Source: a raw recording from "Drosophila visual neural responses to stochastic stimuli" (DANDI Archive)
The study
The authors altered ion channel expression in single neuron types of the fruit fly motion-detection circuit to ask how the timing of excitatory and inhibitory inputs relates to speed tuning. Direction-selective T4 cells (light edges) receive excitation from Mi1 and Tm3 and inhibition from Mi4 and CT1.

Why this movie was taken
It is one of many recordings of neural responses during visual stimulation, and was not chosen for what it shows. It is from a living female fly overexpressing the potassium channel slowpoke in Tm3; other files show unmanipulated controls. The single panel is two-photon fluorescence (930 nm) of Tm3 neurons in the optic lobe with GCaMP6f, brighter when calcium rises. The clip is an excerpt (raw frames 363-1142 of 11577), 4 raw frames averaged per frame, 195 frames over 0-59.69 s, about 0.31 s apart. Times assume 13 Hz; the series header says 3 Hz, taken to be an error. The stimulus shown is not stored, the scale is not recorded, and the view may be rotated or mirrored. Frames appear already motion-corrected, which can leave black margins and jumps; 1 px smoothing, fixed contrast set for this movie alone. Horizontal stripes or uniform flicker are probably stray stimulus light.

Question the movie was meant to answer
Does Tm3 calcium fluorescence change over time during the visual-stimulus session in a slowpoke-overexpressing fly, and if so where and how?

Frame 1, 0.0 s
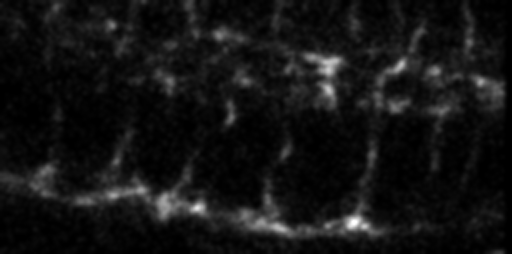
Tm3 neurons carry light-increment signals inward through the medulla. From other work, each takes strong input from the lamina cell L1, drawn from several neighbouring columns, branches in several medulla layers, and excites T4 dendrites in layer M10 before its axon continues to the lobula (PMC4496578). T4 weighs that drive against Mi1 excitation and Mi4 and CT1 inhibition, so the time course of Tm3 output should influence which speeds T4 prefers. Here Tm3 carries extra Slowpoke, a potassium channel opened by calcium and depolarisation. More of it would probably repolarise the cell sooner and shorten or shrink its calcium responses, though that cannot be judged without the control flies.

The repeating, roughly parallel neurites are Tm3 processes, spaced much like columns. They link a patchy arbor layer to a thin, nearly continuous one, and further neurites leave the patchy layer on its other side. The thin layer is probably M9/M10, where Tm3 contacts T4, and the patchy one around M4/M5. The orientation is not given, however, and in control flies soma-like bodies lie outside the thin layer, so a distal M1 arbor is not excluded.

GCaMP6f is brightest in swellings within both layers and dim in the connecting neurites. This may reflect resting calcium, indicator amount, or how much of each process lies in the focal plane, so one frame cannot show which Tm3 cells are responding.

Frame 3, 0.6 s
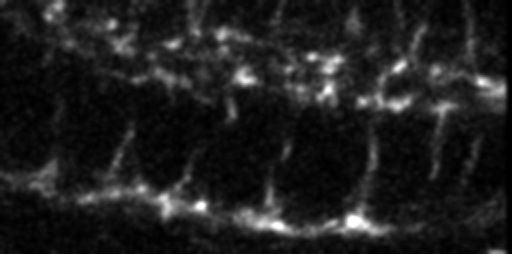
Tm3 cells across the whole array probably respond together to a field-wide brightening. Within 0.3 s nearly all arbors, connecting neurites and thin-layer terminals rise together, typically by about half, and many arbors continue to about twice their quiet level by 0.6 s. The unlabelled gaps between neurites also step up by a small, nearly uniform amount, which probably marks stray light from the visual display. The stray light is far too weak to explain the added arbor signal, so it more likely marks a stimulus than causes the rise: an increase in light would depolarise Tm3 through L1 and admit calcium in every column at once, without a sweep.

The terminals peak at 0.3 s and the arbors at 0.6 s. In the second step some arbors also change form: the bright branched arbor breaks into separate swellings, fine side branches appear in neighbouring columns, and the complete column's neurite, the one best traced from the thin layer into its arbor, loses that join. Tm3 cells cannot rebuild branches in 0.3 s, so a shift in depth contributes as well.

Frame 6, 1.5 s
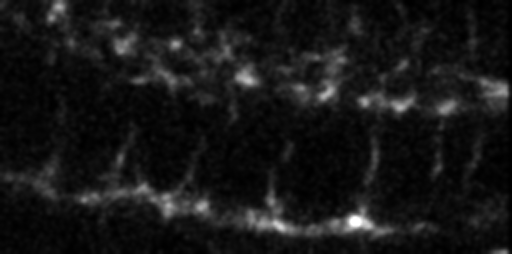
Tm3 calcium splits into brief and lasting parts after the shared peak. Terminals and the outer swellings of the patchy layer, including the complete column's oblique outer branch, fall back to or below their quiet level by about 1.2–1.5 s, many of them most sharply in the first 0.3 s. Swellings deeper in the patchy layer, on the side facing the terminals, stay at roughly one and a half to three times their quiet level. The faint uniform light in the unlabelled gaps also persists, so the presumed stimulus is probably still on.

A transient response in some processes and a sustained one in others could follow from different inputs or calcium handling in different Tm3 sublayers. Extra Slowpoke could hasten the brief part, but this fall alone cannot show that. A change of focal plane that favours the inner swellings would look similar, and some depth change is likely, because the complete column's neurite rejoins its arbor at 0.9 s and then weakens again.

The fall is uneven: the swelling at the base of the complete column stays bright while its neighbours dim, so uniform bleaching or a general loss of signal is unlikely.

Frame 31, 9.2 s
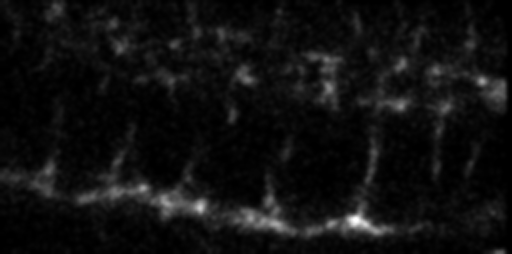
Tm3 arbors lose their sustained signal when the presumed light goes off, and the cells then settle without a clear second response. The inner swellings of the patchy layer hold their level until about 2.2 s, then fall by roughly half by 2.8 s. The faint uniform light in the unlabelled gaps ends between 2.2 and 2.5 s, so it lasted about 2 s. That match in timing supports a light-driven calcium rise that clears once L1 drive to Tm3 drops. Terminals also reach their lowest level around 2.5–2.8 s, and even the swelling at the base of the complete column fades somewhat.

The outer swellings do the opposite next: several double or triple between 2.5 and 3.4 s, the arbor beside the complete column gains a ladder-like form, and neurite segments sharpen. This points to a new focal depth, perhaps with some calcium return. The terminals recover by about 4.0 s. From then to 9.2 s most structures only fluctuate, with inner swellings below their 1.5 s level and terminals relatively bright.

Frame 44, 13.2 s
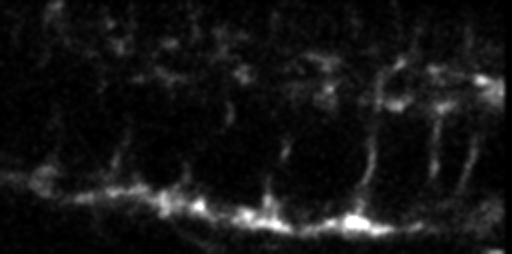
Tm3 terminals across most of the thin layer have a sudden calcium rise at the end of this interval, after about 3 s with little sustained change. By 13.2 s terminals from the middle of the array to the near edge brighten together, to about 1.3–1.7 times their quiet level, and the bright area at the base of the complete column broadens. Arbors at the near edge, just beyond the complete column, begin to rise too, by up to about 1.6 times, and the neurites joining the layers there brighten with them. Terminals at the far end and the remaining arbors change little.

A visual input reaching some columns could depolarise these Tm3 cells and open calcium channels in their terminals, where release onto T4 would be expected. The unlabelled gaps do not brighten as they did in the first 2 s, so stray light does not explain it. Depth has also shifted: the ladder-like arbor loses much of its form and the far-end terminal becomes rounded. Better focus on one side of the array could therefore explain part of the rise, and without stimulus timing it cannot be called a visual response.

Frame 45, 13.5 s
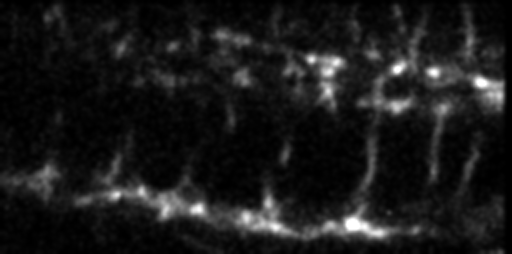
Tm3 arbors in the patchy layer now have a calcium rise, starting at the near edge, although a depth shift contributes. In the complete column, its neighbours and the near edge, arbor swellings brighten to as much as two to three times their quiet level within 0.3 s. The swelling on the outer side of the complete column keeps its place and outline, as expected if calcium enters a depolarised arbor. Arbors toward the far end change less, and the neurites joining the two layers stay about as bright, so a uniform light artefact is unlikely.

Focus has also changed: the adjacent arbor resolves into a branched form, neurites beyond the patchy layer appear in several columns, and the rounded far-end terminal becomes angular again.

The terminals as a whole remain about a third above their quiet level. Those in the middle and at the complete column begin to fall while those toward the far end rise, so the terminal signal is moving along the layer and clearing rather than vanishing with a movement. It began about 0.3 s or more before most arbors responded. Calcium starting first in the output layer is unexpected if both layers show the same cells; the plane may instead cut terminals and arbors of cells that view different places.

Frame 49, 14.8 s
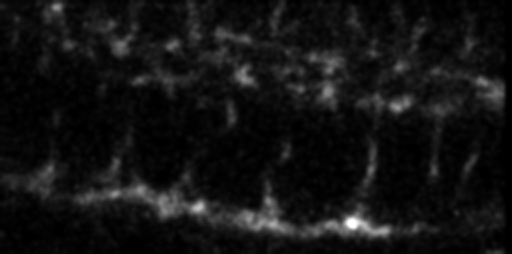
Tm3 arbors in the patchy layer now show a probable calcium transient that sweeps across columns and then clears. At 13.5 s it is strongest in the complete column and its neighbours near that end of the array. By 13.8 s those outermost arbors are already dimming, while arbors farther toward the far end reach their peak, and the V-shaped far-side swelling peaks at about 14.2 s. Each arbor stays above half its peak for only about 0.6 s.

Medulla columns map visual space, so an edge or bar moving across the eye could depolarise neighbouring Tm3 cells in this order, although the stimulus is unknown. Several far-side swellings keep their outlines, and the neurite below one barely brightens, favouring calcium over refocusing. A tilt could still contribute, because outer neurites fade near the complete column as others appear farther along.

The terminals, whose rise came first, are mostly back near their quiet level by 13.8–14.2 s, while the middle arbors are only now at their peak. Their response therefore runs about half a second ahead of the arbors beside them and is nearly simultaneous along the layer. The complete column's base stays bright but shrinks.

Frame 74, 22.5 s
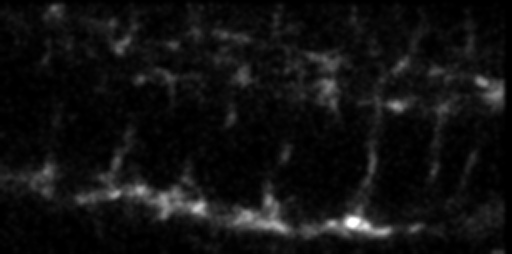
Tm3 cells show no second travelling calcium transient here; their arbors fluctuate at low calcium while the thin-layer terminals stay comparatively bright. Patchy-layer arbors continue to dim until about 16.0 s. At 17.8–18.5 s the outer swellings of the complete column and the near edge of the array brighten together, some nearly doubling, then mostly fade by 22.5 s. No ordered sweep across columns accompanies this, and nearby neurites brighten too, so a depth change is at least as likely as a Tm3 response. The terminals also brighten slowly, by roughly 15% around 18–21 s, which fits the same drift in depth or a small sustained calcium rise.

Supporting a depth change, the complete column's neurite gradually becomes traceable from the thin layer through the patchy layer and into an oblique outer branch, clearest from about 18.5 to 21.2 s. The neurite was probably continuous all along, lying partly outside the plane.

The swelling at that column's base stays brightest throughout, even while arbors change. Its brightness may reflect high resting calcium, dense indicator or a thick terminal, but its core reaches the top of the display range, which would hide small changes.

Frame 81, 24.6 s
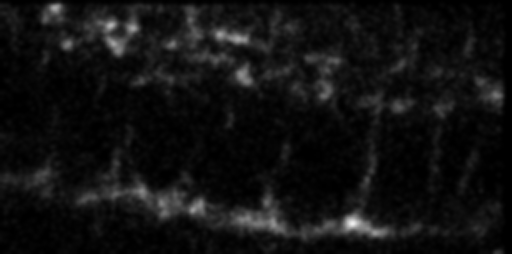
Tm3 arbors on the far side of the array probably begin a second calcium rise at the very end of this interval, after about 2 s of low, fluctuating signal. The V-shaped swelling there brightens slightly at 24.3 s, then strongly by 24.6 s together with smaller swellings around it and an elongated arbor a few columns nearer the middle. Several keep their positions, as expected if calcium enters depolarised processes.

The rise is confined mainly to the outer part of the patchy layer. The branched arbor just inside it barely changes, and arbors near the complete column stay similar or dim. Local calcium entry, or input to only some Tm3 cells, could explain this. However, new swellings appear, while connecting neurites and several terminals fade, including the complete column's base, so a tilt or depth shift probably contributes.

Unlike the 13.5 s transient, this one starts away from the complete column. Whether it spreads or clears will help separate calcium from movement.

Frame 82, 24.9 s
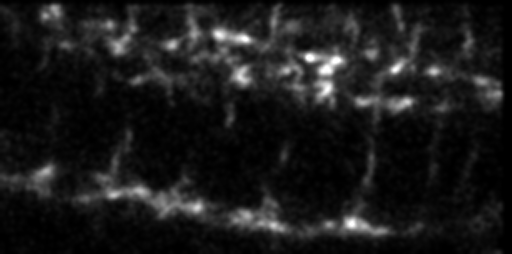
Tm3 calcium now rises in arbors of the complete column and its neighbours, while the outermost of the far-side arbors that led at 24.6 s begin to clear. Within 0.3 s, the adjacent arbor's swellings brighten several-fold, as do those flanking the complete column's neurite and its oblique outer branch, largely where they were already faintly visible. The small swellings around the V-shaped one dim while the V itself stays near its peak, and the elongated arbor nearer the middle nearly doubles again, to about four times its quiet level. Arbors at the near edge have barely risen.

This order, from the far side toward the complete column, is opposite to the 13.5 s transient. An edge or bar crossing the eye the other way could recruit Tm3 columns like this, although two time points cannot establish direction.

The complete column's connecting neurite and base brighten little, which argues against a uniform light artefact. Depth still contributes: outer neurites appear across many columns, and the adjacent arbor's ring-like swelling becomes branched. The far-end terminal brightens modestly, while the other terminals only recover to about their quiet level, so no terminal wave matches the arbors yet.

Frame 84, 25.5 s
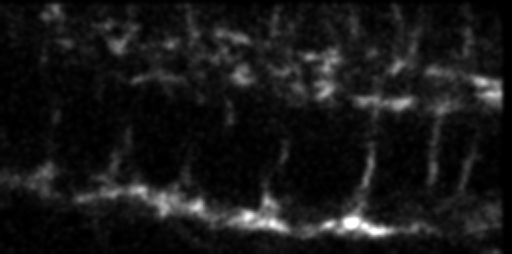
Tm3 arbors now complete a probable calcium wave that passes the complete column and reaches the near edge of the array, strengthening the case for a sweep opposite to the one at 13.5 s. The elongated middle arbor and the branched arbor beside the complete column fade at 25.2 s and again at 25.5 s, largely keeping their outlines, as expected when calcium is cleared. The edge arbors instead peak at 25.2 s, at up to about 2.4 times their quiet level, and are still raised at 25.5 s. The wave has crossed the array in only about 0.5 s. An edge or bar crossing the eye the other way could produce this order, though the stimulus is unknown.

The terminals now respond too: by 25.2 s those from the middle to the near edge rise together, to about 1.3–1.6 times their quiet level, while the far-end terminal dims. At mid-array they follow the arbors by about 0.3 s, whereas at 13.2 s they led. A fixed delay in voltage spread or calcium entry within one cell could not reverse like this. The plane more likely cuts terminals and arbors of Tm3 cells that view different places, so their order depends on the path of the stimulus. Tilt remains plausible, because connecting neurites beyond the complete column also sharpen.

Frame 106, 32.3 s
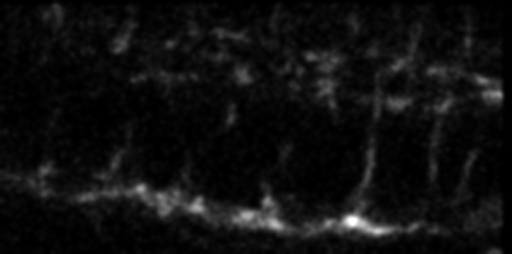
Tm3 arbors return to low, fluctuating calcium after the second probable wave, and no third wave appears. The edge arbors, last to brighten, lose much of their signal by 26.8 s. The row beside the complete column fades more gradually, with a small rebound around 28.9 s that is no larger than earlier fluctuations. Falling back to a similar quiet state after both events fits brief Tm3 drive followed by calcium clearance better than a lasting displacement of the brain.

Terminals in the thin layer lose most of their added signal by about 25.8 s, as fast as the arbors, which supports a brief terminal response alongside the wave. They then dim further over several seconds, while the complete column's base stays brightest. That slower part is too slow for GCaMP6f decay after one brief response, so it may reflect declining sustained calcium, bleaching or focal drift. Drift contributes: by 32.3 s the complete column's neurite is again traceable through the patchy layer toward its oblique branch, as around 18.5–21.2 s, while a neighbour's neurite segment fades.

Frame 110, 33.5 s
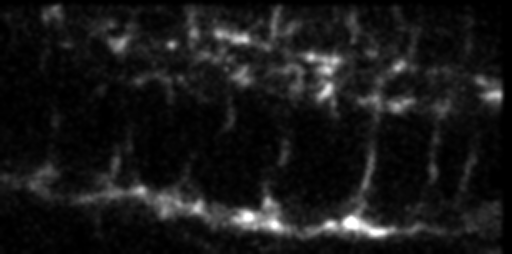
Tm3 cells probably undergo a third calcium wave, travelling from the far side toward the complete column, as the second did about 8 s earlier. Far-side arbors brighten by 32.9 s, the elongated middle arbor by 33.2 s, and the branched arbor beside the complete column, with swellings flanking its neurite, by 33.5 s. Far-side arbors are then already fading, while those beyond the complete column have yet to rise clearly. The repeated order supports a visual edge or bar recruiting successive columns, though the stimulus remains unknown.

Terminals now follow the same sequence in step with the arbors: the far-end terminals peak near 32.9 s, those nearer the middle by 33.2 s, and the complete column's base stays bright and broadens at 33.5 s. Calcium therefore enters the layer where Tm3 probably drives T4, with neither the lead seen at 13.2 s nor the lag seen at 25.2 s. A stimulus moving more nearly along the imaged row would reach both layers together.

The elongated arbor largely keeps its outline, favouring calcium, but a hook-like arbor emerging beside the branched one and sharpening outer neurites show that depth may contribute.

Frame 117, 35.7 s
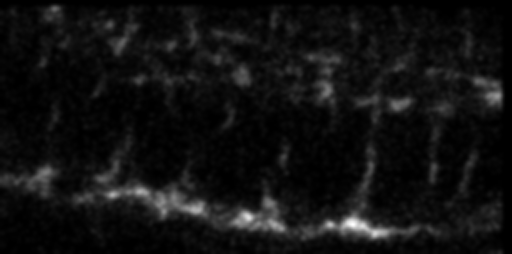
Tm3 arbors now complete the third probable calcium wave and clear it within about a second. At 33.8 s the arbors at the near edge brighten, as does a swelling just beyond the complete column, while the elongated middle arbor and the branched arbor are already fading. By 34.2 s these two have lost most of their signal and the edge arbors are dimming. The wave has therefore crossed the array in about 1 s in the same order as the second, as expected if a moving stimulus drives successive columns.

The fading arbors remain faintly visible in place to 35.7 s, which favours calcium removal over a lasting focus shift. The hook-like arbor dims with its neighbours, so its appearance was probably partly calcium. A compact swelling between the elongated and hook-like arbors changes little, so the loss is not uniform.

The complete column's base stays bright at 33.8 s, then dims modestly, while the middle terminals fade earlier. This fits a smaller terminal wave above high resting fluorescence.

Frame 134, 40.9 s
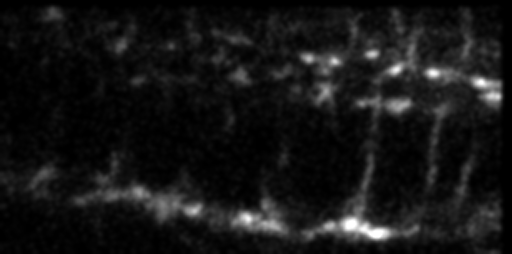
Tm3 cells probably begin a fourth calcium event in the complete column, its neighbours and the near edge of the array, after about 4 s of low, fluctuating signal. Until 40.0 s the arbors hold no sustained change. By 40.9 s the complete column's oblique outer branch and the outer swellings toward the near edge brighten several-fold in place, and the swellings flanking its neurite brighten less, while far-side arbors stay low.

This resembles the 13.5 s event more than the last two waves, so it may be a stimulus entering from the near edge; one time point cannot show direction. The event follows the third by about 8 s, as the third followed the second, which suggests a repeating stimulus.

The complete column's terminals also brighten and broaden, consistent with calcium reaching Tm3 outputs. Far-side terminals and neurites dim while outer neurites and a compact new swelling appear near the complete column, so tilt probably exaggerates the contrast.

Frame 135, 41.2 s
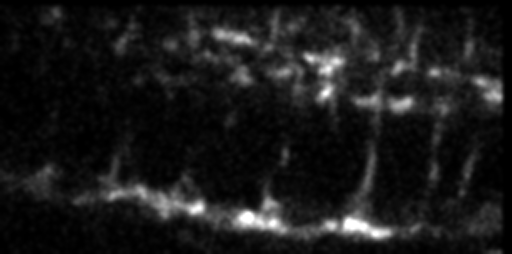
Tm3 calcium probably now spreads from the complete column toward the far side, so this fourth event looks like a wave running the same way as the one at 13.5 s, opposite to the second and third. Within 0.3 s the complete column's oblique outer branch and the near-edge arbors dim, while the branched arbor beside it and the elongated middle arbor brighten strongly, mostly where they were already faintly visible. Arbors farther out stay low, as expected if the stimulus has not reached their columns. Waves in both directions fit edges or bars moving across the eye in different directions, and are harder to explain by one repeated brain movement.

Middle terminals brighten as the outer part of the complete column's base dims, so calcium in the output layer probably shifts the same way. Depth still contributes: the X-shaped swelling becomes an oblique one, the compact new swelling fades, and an outer neurite appears near the elongated arbor.

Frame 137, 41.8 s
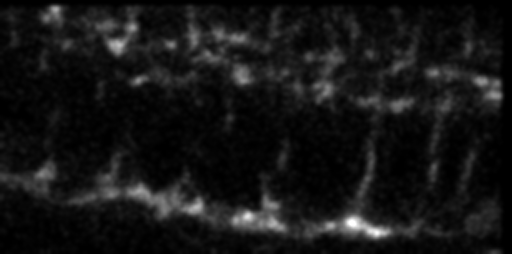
Tm3 calcium now reaches the far side of the array, so the fourth event becomes a probable wave crossing most of the visible columns in about 1 s, opposite to the second and third. The branched arbor beside the complete column loses much of its signal by 41.5 s, while the elongated middle arbor stays bright and the V-shaped far-side swelling begins to rise. By 41.8 s the middle arbor has dimmed, and the V-shaped swelling and the outermost far-side arbors are brighter. This relay fits a moving edge or bar exciting successive columns.

Terminals probably follow the same order: those in the middle dim while the far-end terminal brightens, so calcium in the Tm3 output layer appears to track the wave. The complete column's base remains brightest despite fading somewhat, again suggesting high resting fluorescence.

The fading branched arbor stays recognisable, favouring calcium clearance, although a fine process linking it toward the complete column appears only at 41.5 s, so depth still varies.

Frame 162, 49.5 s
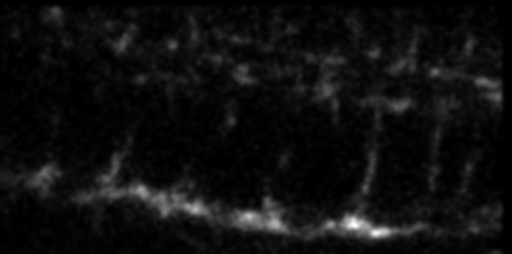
Tm3 arbors clear the fourth probable calcium wave, and both layers then settle without a sustained new response. The V-shaped far-side swelling and its neighbours, last to brighten, lose most of their added signal by 43.1 s. They remain faintly recognisable afterwards, as expected when calcium is removed from processes still in the focal plane. Extra Slowpoke could shorten such a response, but this fly alone cannot show that.

Terminals fall less. The far-end terminal dims and becomes diffuse, while the complete column's base stays brightest, consistent with high resting fluorescence. Depth still varies: a neurite segment below the middle arbors sharpens at 43.1–44.3 s as the arbors dim, and the complete column's neurite becomes traceable into its arbor.

No clear fifth wave is evident by 49.5 s, more than 8 s after the fourth began. My suggested 8 s repeat is therefore uncertain, especially as about 11 s separated the first and second waves.

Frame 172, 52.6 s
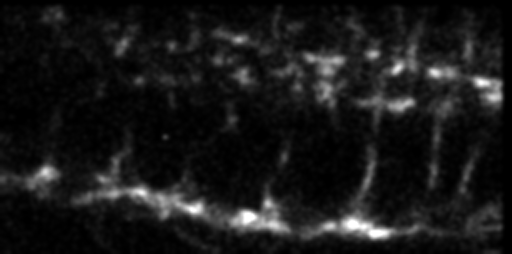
Tm3 cells begin a fifth probable calcium event, and the terminals lead it. The arbors only fluctuate until 52.0 s. At 52.3 s terminals from the middle of the array to the near edge brighten almost together, to about 1.3–1.7 times their quiet level, the bright area at the complete column's base broadens, and the near-edge arbors start to rise. By 52.6 s the near-edge swellings and those flanking the complete column's neurite have brightened about two- to threefold, and the branched arbor somewhat less, largely in their earlier positions, as expected if calcium enters depolarised processes. Far-side arbors stay low, so this repeats the start of the 13.5 s event, including its early terminal rise. One time point cannot show whether the arbor signal will sweep toward the far side.

The event begins about 11–12 s after the fourth, similar to the gap between the first and second. Spacing is therefore uneven, perhaps because the stimuli vary or some fail to drive these columns.

The far-end terminal brightens at 52.6 s without a matching arbor rise, and outer neurites sharpen, so a depth shift probably contributes.

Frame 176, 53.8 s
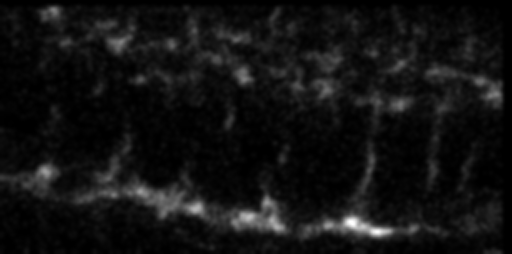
The fifth calcium event proves to be a probable wave through the Tm3 arbors, running from the near edge toward the far side as the first and fourth did, and then clearing. At 52.9 s the near-edge arbors are already fading, while the inner part of the branched arbor, the elongated middle arbor and small far-side swellings peak. By 53.2 s these have dimmed and the V-shaped far-side swelling is clearest; all are low by 53.8 s. A third sweep in this direction, alongside two in the opposite one, strengthens the case for moving stimuli driving successive columns.

The terminals, which rose first at 52.3–52.6 s, are already falling by 52.9 s as the middle arbors peak. They therefore run about half a second ahead of the neighbouring arbors and nearly together along the layer, as at 13.2 s. The fourth wave had the same arbor direction but almost no such lead, and took longer to cross. Stimuli on different paths could produce this if the plane cuts terminals and arbors that view different places; local calcium handling alone should give a fixed order. Tilt could still contribute, since outer neurites fade near the edge and appear farther along. The complete column's neurite stays traceable throughout, arguing against a large focus loss there.

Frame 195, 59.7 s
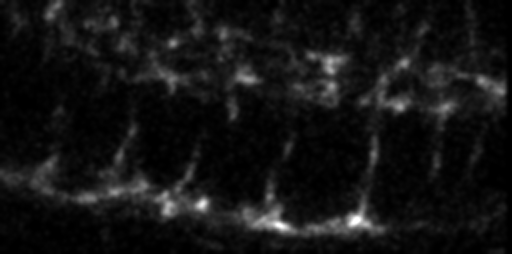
Tm3 arbors show no clear sixth calcium wave as the excerpt ends; most of the change here probably comes from a new focal depth. Between 53.8 and 55.7 s, the arbor beside the complete column resolves into its ladder-like form, connecting neurites sharpen toward the middle and far side, and the complete column's curved lower neurite straightens. Much of this arrangement then persists for about 4 s, unlike the five waves, which crossed the columns and cleared.

The complete column's base loses its outer extension, dims to about its neighbours' level at 55.7–56.6 s, then recovers. Its brightness therefore depends partly on the plane, so my repeated case for high resting fluorescence there was too strong.

By 59.7 s the near-edge arbors and the complete column's oblique branch brighten modestly. This could be early calcium entry, but the edge merely regains roughly its earlier level and the neurite sharpens too. Overall, travelling arbor signals remain the best evidence for Tm3 responses; the effect of extra Slowpoke needs the control flies.

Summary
Tm3 neurons carry light-increment signals through the medulla; in other work, each is driven strongly by L1 and excites T4 in M10 (PMC4496578). Here their patchy arbor layer, probably near M4/M5, connects to a thin layer, probably M9/M10 terminals, though the orientation is unproven. Tm3 calcium first rose across all columns at 0.3–0.6 s, together with a faint uniform brightening that lasted about 2 s and was probably stray display light. Inner arbor swellings stayed raised until that light ended; outer swellings and terminals fell back within about a second. Five probable waves then crossed the arbors. Those at about 13.2–14.2, 40.9–41.8 and 52.3–53.2 s ran from the near edge, beside the complete column, toward the far side; those at 24.6–25.5 and 32.9–34.2 s ran the other way. The arbor signal crossed in about 0.9 s in the third and fourth waves and about 0.5–0.7 s in the others, each arbor staying above half its peak for roughly 0.6 s. Terminals rose in all five, more weakly than the arbors. Moving edges or bars that depolarise successive columns would explain this, and non-directional Tm3 cells would respond either way, before T4 computes direction. Changes after 53.8 s are mostly a new focal depth.

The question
Largely answered for where and how. Tm3 fluorescence changes as one shared rise at the start and as brief, travelling rises in the arbors, which average about 1.5–2.3 times their quiet level, with terminals at about 1.2–1.4 times. At 13.5 s the near-edge and complete-column arbors are bright; at 41.2 s the branched and elongated middle arbors peak after the near edge; at 25.5 s the near edge is still raised as the middle fades, the opposite order. Many arbors kept their outlines and returned to a low signal, favouring calcium over movement. By contrast, 0.0 and 59.7 s share sharper neurites and a similar form, showing that depth also varied. The first rise is probably a response to light, but the stimuli behind the waves are not stored. Slowpoke's effect cannot be judged: two of the three control clips examined show responses lasting several seconds about every 10 s, so they probably saw a different stimulus.

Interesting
1. Terminal timing depended on the wave. At mid-array the terminals led the arbors by about 0.5 s at 13.2 and 52.3 s, lagged by about 0.3 s at 25.2 s, and kept pace in the third and fourth waves. A fixed delay inside one cell cannot reverse, so the plane probably cuts terminals and arbors viewing different places, and stimuli moved along several axes. Confidence is moderate; mapping each receptive field, with volumetric imaging and a calcium-insensitive marker, would test it.

2. The complete column's outer swelling led those flanking its neurite in all five waves, by roughly 0.1–0.4 s, whichever way the wave ran; the V-shaped swelling likewise followed the one outside it by about 0.2 s. Sublayers may differ in input or calcium handling, or belong to different cells. Confidence is moderate that the order is real and low for its cause; sparse single-cell labelling and faster imaging would help.

3. During the first 2 s, inner swellings gave a sustained signal and outer ones a transient one. If this is not refocusing, one Tm3 layer may carry both the light level and its onset. Confidence is low; repeated full-field steps, with and without extra Slowpoke, would test it.

